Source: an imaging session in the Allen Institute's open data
# A motor cortex neuron that kept its burst but missed its cues

Experiments that pay a mouse for activating one neuron usually tell a story of improvement. This one runs the other way. The chosen cell, in the upper layers of primary motor cortex, did the job from the first trial: a tone sounded, the cell fired a large burst, and water arrived a second or two later. Then the experimenter made the task harder. The burst grew no taller. It followed the tone on only about a third of trials, and the reward rate fell by more than half.

The burst appears to be a ready-made event, perhaps part of a body movement, set off by the start of a trial or by a small step of the water spout. Thirteen neighbouring cells show some of what surrounds that launch. After the task, three task cells subsided and nine quiet cells tripled their activity.

## The circuit and the task

The mouse was a head-fixed male, almost six months old, whose excitatory neurons made the calcium indicator GCaMP6s. Fourteen hand-picked cells were imaged about 19 times a second, 125 µm below the surface, in upper layer 2/3. Activity is given here as the percentage rise in fluorescence above a cell's baseline. It reflects groups of spikes and outlasts them.

One cell, the conditioned neuron, controlled a motorised water spout. Each trial began with the spout withdrawing and, 0.18 s later, a tone. The brighter the cell, the faster the spout stepped closer. Even with the cell silent it crept forward, usually one step just after the tone and another about every 3.5 s. If it covered 6 mm, or nine steps, within ten seconds, a lick released water. Every trial ended with a flash of light lasting about two seconds, and the next waited until the cell was quiet.

The mouse completed 100 trials in just under 20 minutes and was rewarded on 74. On trial 12 the gain between cell and spout was halved, and by trial 15 the brightness needed to drive the spout had been raised by about a tenth. The cells were also watched for about four minutes before the task and in three periods afterwards.

In published work on this task, conditioned neurons typically increase their activity over tens of trials, success improves, and few surrounding cells change as much (Daie and colleagues, 2026 preprint, PMC12991118). That study deliberately chose cells with weak responses to the start of a trial. This cell was different. All the measurements below come from this one session in one mouse.

## 1. The burst kept its height but adjusted its length

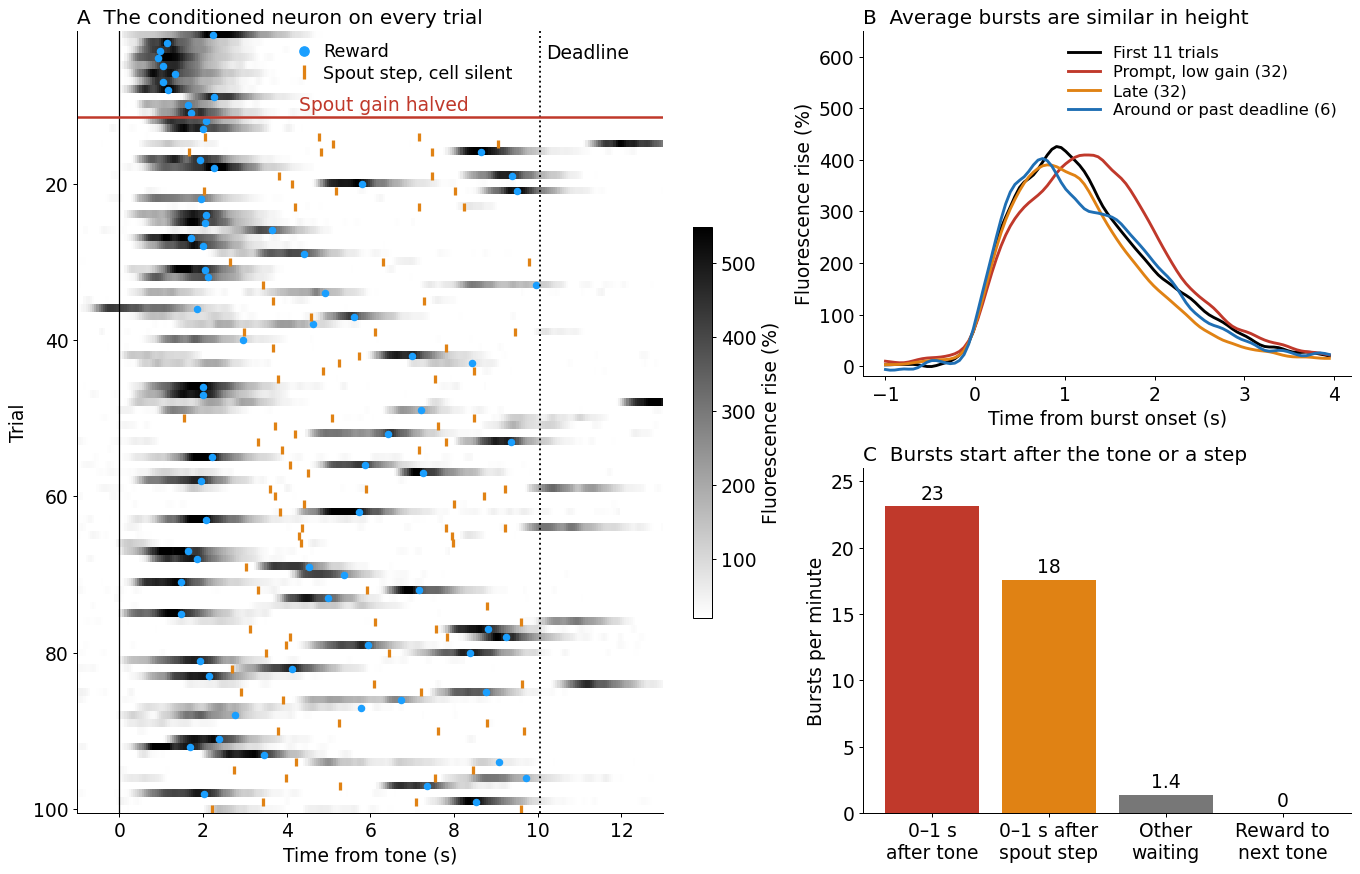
The conditioned neuron produced 81 bursts, meaning rises of more than 200%. The median burst peaked at 480% and stayed above half its peak for 1.55 s. Four in five peaked between 290 and 590%. Another 22 events were smaller, so the cell was not strictly all-or-none, but bursts decided the outcome. A burst occurred in 73 of the 74 rewarded trials. In 25 of the 26 misses there was none before the last half-second.

The burst did not have to be learned that day, for it was full-sized on the first trial. The cell also burst 13 times before the task, although those bursts were smaller, typically 300%, and more varied. Nor did the burst grow when more was demanded (panel B). Its median peak was 490% before the gain was halved and 480% afterwards, with no trend across the session. The indicator had room to report more, since one burst before the task reached 890%.

Duration was more flexible. Among bursts that closely followed the tone, the time needed to bring the spout in lengthened from 0.88 to 1.55 s, and the burst widened from 1.44 to 1.65 s. At low gain, bursts were also shorter when the spout had a head start. From onset to half decay they took 2.1 s when it had eight or nine steps to go, and 1.5 s when it had five or fewer. Most faded to half between 0.35 and 0.8 s after the spout arrived.

Six bursts came around or after the deadline, when the spout had all but stopped, and earned nothing. They still reached a median of 390% and lasted 1.6 s. Reward is therefore not needed to end a burst, and a moving spout is not needed to sustain one. The likely explanation is that the cell belongs to an existing pattern of network activity, whose length feedback can shift by about half a second.

## 2. What failed was the launch, and the spout gave second chances

On each of the first 13 trials the conditioned neuron gave a prompt burst, one that began no later than two seconds after the tone. The typical delay was 0.4 s. But over the 89 trials at low gain, only 32 had a prompt burst: 14 of the first 29, then 9 of 30, and 9 of 30 again. Nine other trials opened with only a small response. On rewarded trials, the median time to bring in the spout rose from 1.1 to 4.3 s. Rewards fell from about 8 to 3.5 a minute.

The bursts remained strong enough, since 42 of the session's 43 prompt bursts won water. Most of the cost came from waiting for them. The trial's start still mattered: a burst began within a second of the tone on 33% of low-gain trials, against 7% expected from chance timing.

The 32 late bursts, which came further into a trial, mostly had a cue as well (panel A). Twenty-seven began within a second after a step of the creeping spout, although those seconds made up only 30% of the wait. The step came first. Of 96 isolated steps taken while the cell sat at baseline, 28% were followed by a burst, typically 0.4 s later.

At low gain, a step was thus almost as effective as the tone (panel C). Bursts began at a rate of 23 per minute in the second after the tone, 18 in the second after a step, and only 1.4 during the rest of the wait. Between a reward and the next tone, eight minutes in total, the cell never started a burst.

This suggests that the burst was mainly a reaction to something the mouse heard or felt. In the published version of the task, a pole on the spout reports its approach to the whiskers. Because a burst then drives further steps, cell and spout may form a loop that one step can ignite.

Why the start of a trial lost its hold is uncertain. The decline began two trials after the gain changed, so a slower spout may have made a prompt effort less worthwhile. But the change was made once and never reversed, and fading arousal or thirst could give the same result. The mouse did keep drinking eagerly, with a median of 13 licks in the two seconds after water, compared with 15 at the start.

## 3. The brain moved when the neuron burst

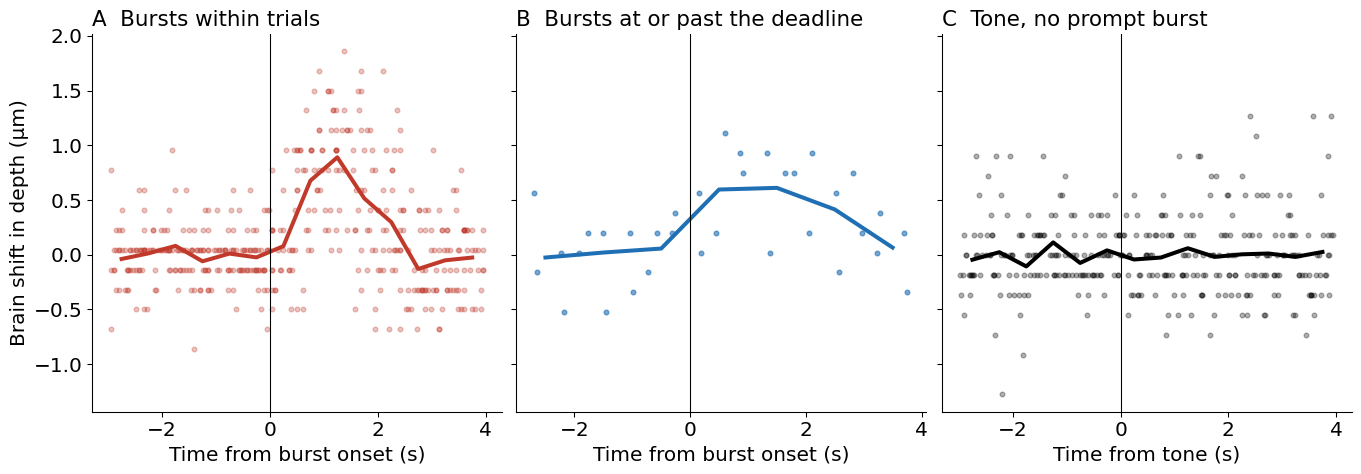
Bursts came with a small displacement of the brain, averaging about 0.7 µm in depth and peaking near 0.9 µm roughly a second after burst onset. The depth shift followed the conditioned neuron more closely than any other cell, with a correlation of 0.55 against at most 0.27. It also accompanied the few unrewarded bursts, so drinking does not explain it. The brain moved sideways too, usually by under a micrometre but by about 2 µm on the easy trials. A tone without a prompt burst produced a sideways shift but none in depth.

The displacement is very unlikely to have created the signal. A micrometre or two is small beside a cell body. The cell brightened almost sixfold, began doing so before the measured depth shift, and faded smoothly with a time constant of about 0.7 s, as a calcium signal should.

Body movements are a well-known cause of brain motion in awake mice (see PMC7318612). The simplest reading is that the mouse performed a particular action, perhaps a push or a change of posture, and that the conditioned neuron is part of that action. This would explain why a full burst was available from the outset.

The reading remains an inference. No video was available, and depth was estimated only about once a second, from images that neural activity itself alters. The link was also weaker before the task, with a correlation of 0.19.

## 4. An early cell answered both cues, but did not decide the outcome

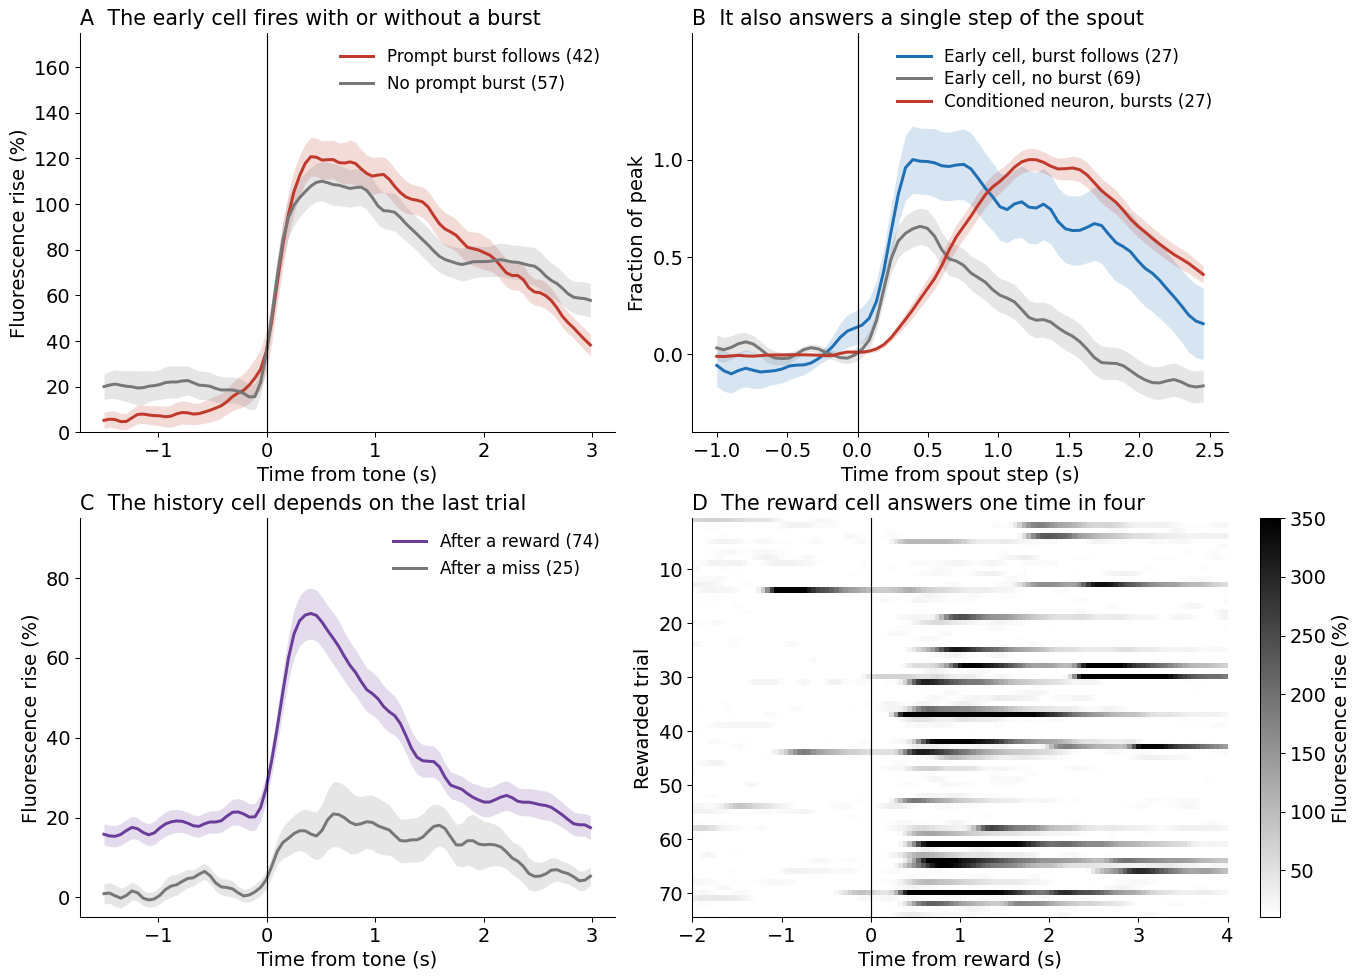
One neighbour, here called the early cell, responded to the start of 80 of 99 trials. It reached half its peak only 0.13 s after the tone, early enough that the withdrawal of the spout may have been its real trigger.

Its response did not fade when the conditioned neuron became unreliable. It averaged 81% on the easy trials and 89% afterwards. It was only slightly larger when a prompt burst followed, 98% against 81% (panel A). News that a trial had begun was still reaching this patch of cortex when the conditioned neuron failed to burst.

The early cell also answered the creeping spout (panel B). It responded to 50 of the 96 isolated steps, reaching half its peak in just over 0.2 s. Its rise averaged 55% when a burst followed and 35% when none did, a difference within step-to-step variation. It fired about 16 times a minute while the mouse waited, about half of those times just after a step, and dropped to about two a minute after a reward.

The early cell rose about 0.45 s ahead of late bursts, and had a distinct event just before 20 of the 32. But only 20 of its 86 mid-trial events led to a burst, and a lead of almost half a second is much too long for a simple synaptic relay. More probably both cells react to the same step, one quickly and the other slowly and less often. The early cell may report the sound or touch of the spout, or a small orienting movement that it provokes.

What tips the balance was barely visible in these cells. Their joint activity before the tone predicted prompt bursts only weakly on held-out trials, scoring 0.63 where 0.5 is chance and 1 is perfect. The clearest hint was one otherwise quiet cell, which was about 5% dimmer before prompt bursts.

## 5. A second cell's response depended on the previous trial

Another neighbour, the history cell, responded to the start of a trial just as quickly, but mainly if the previous trial had been rewarded (panel C). Its rise averaged 46% after a reward and 12% after a miss. The difference held early, midway and late in the session. The early cell, responding at the same moment, showed no reliable difference of this kind.

The effect bridged at least 5.6 s from water to tone. It was already visible before the trial began, when the history cell sat 20% above baseline after rewards and 4% after misses. Leftover licking was not the cause, because the response was 44% on rewarded-before trials with no licks near the tone.

The conditioned neuron made no evident use of this signal. At low gain, prompt bursts followed 34% of rewards and 40% of misses, and the size of the history cell's response did not predict them.

The cell might carry a memory of the outcome, but a plainer mechanism fits too. After a reward the spout sits at the mouth and then withdraws the whole way. After a miss it withdraws a shorter distance from farther off. A cell sensitive to a nearby moving object, or to the posture the mouse adopts towards it, would look like this. In favour of that idea, the history cell also rose by 23% around late bursts, as the spout approached. Against it, its response after misses did not grow with how far the spout had come.

## 6. Reward recruited one cell strongly, and only sometimes

A fourth cell fired sharply after 19 of the 74 rewards, where about three coincidences would be expected (panel D). These events came a median of 0.45 s after the water and peaked at about 310%. The mouse licked equally with and without them, 12.7 against 12.9 times in two seconds, so the cell was not following the amount of licking.

This reward cell was not dedicated to reward either. About two-thirds of its events during the task fell at other times, and it was as active afterwards, with the task switched off. It may take part in some occasional mouth or paw movement that drinking makes more likely.

Seven further cells brightened by just 7–20% in the second before reward, when the conditioned neuron was some 330% above its earlier level. Such small shared signals could come from surrounding axons and dendrites or from the brain shift, so they are weak evidence that those cells fired. One of the seven, the weak task cell in the next figure, also rose by 7% at the tone. Large, dependable task activity was confined to a few of the 14 cells.

## 7. After the task, the task cells subsided and the quiet cells woke

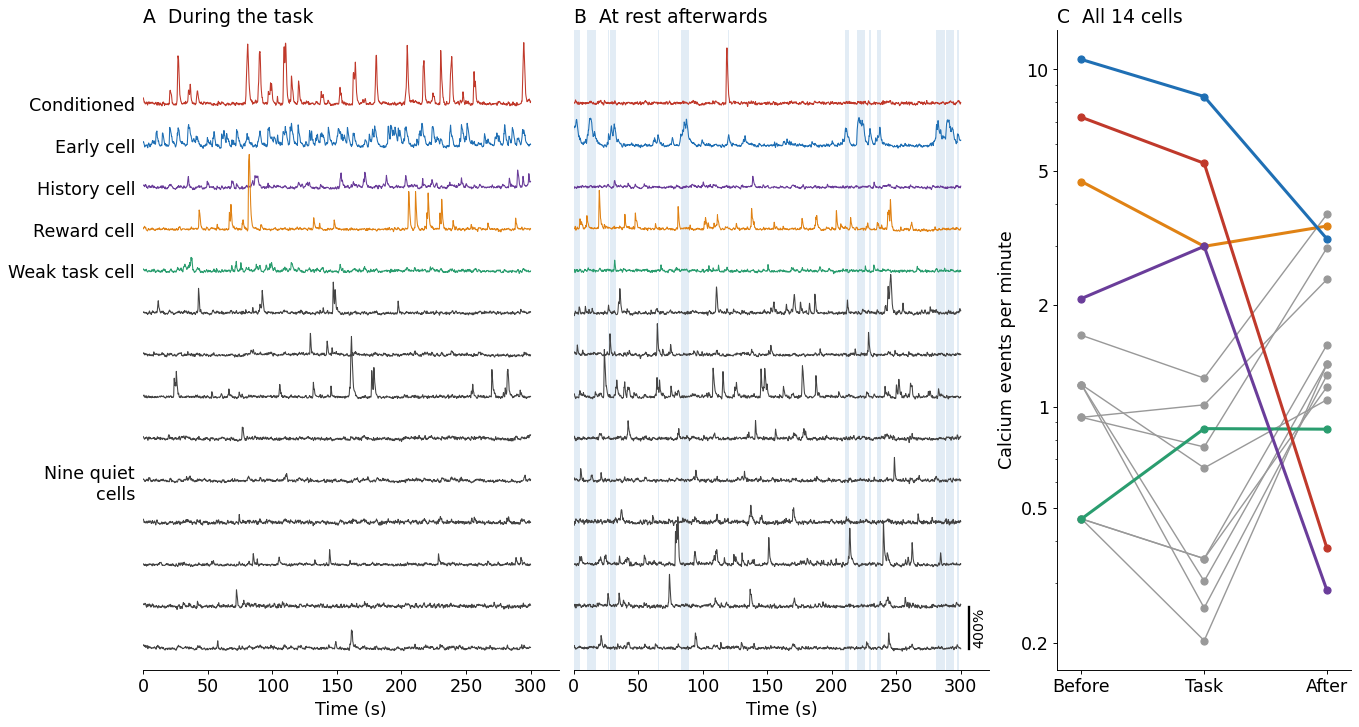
When the task ended, the conditioned neuron almost stopped. Counting all calcium events above 80%, it fell from 5.3 a minute to 0.4 across two rest periods totalling 10.5 minutes. Before the task its rate had been 7.2. The history cell fell from 3.0 events a minute to 0.3, and the early cell from 8.3 to 3.2, which still left it among the busiest. Seventy-four rewards had left no visible increase in the rewarded cell's spontaneous activity.

Nine cells with little part in the task did the opposite. Their average rate rose from 0.57 to 1.86 events a minute, and all nine increased. Most also exceeded their rates before the task, when the group averaged about one a minute.

Loss of focus or bleaching is an unlikely cause. The median imaging depth stayed within a micrometre, the conditioned neuron's baseline brightness fell by less than a tenth, and one of its rare bursts at rest still reached 600%.

The same opposition appeared from second to second. At rest the early cell fired in bouts, shaded blue in panel B, that filled 17% of the time and tended to coincide with more brain motion. Only 7 of the quiet cells' 175 events fell inside those bouts, against 30 expected by chance. Their rate was 0.44 a minute during the bouts, roughly their task level, and 2.1 outside them. The opposition appeared in both rest periods and only marginally during the task. It was absent before the task, when the early cell was active half the time.

A change of behavioural state is the probable mechanism. An alert, thirsty, moving mouse would engage the task cells, while a still and sated one would release the others. Local inhibition or neuromodulation could enforce the division, but neither was measured, and there was no pupil record. On this view the period before the task was already an active state, which makes it a poor baseline for judging learning.

Light is a possible complication, because both rest periods were labelled as including flashes. During the task, however, none of the 14 cells clearly responded to the flash after a miss. Another rest period, between those two, contained 33 brief interruptions of imaging, apparently for light pulses. No cell showed a reliable change once imaging had recovered, and the shift in activity was present before, during and after this period.

## What this circuit suggests

In this mouse, success depended on whether a cue set off a burst. The signal that a trial had started stayed intact in a neighbouring cell, and the burst itself stayed intact in the conditioned neuron. The link between them became unreliable, and about a third of all rewards came only after the creeping spout supplied another cue.

The best guess is that the mouse controlled the neuron through an action it already knew, and that the limit on performance was its readiness to begin that action when prompted. Video of the body, a return to the original gain and a spout that did not creep would test that guess. Fourteen selected cells cannot say how common these roles are. They do show that a cell firing about once a minute during a task can be among the most active in the group a few minutes later.

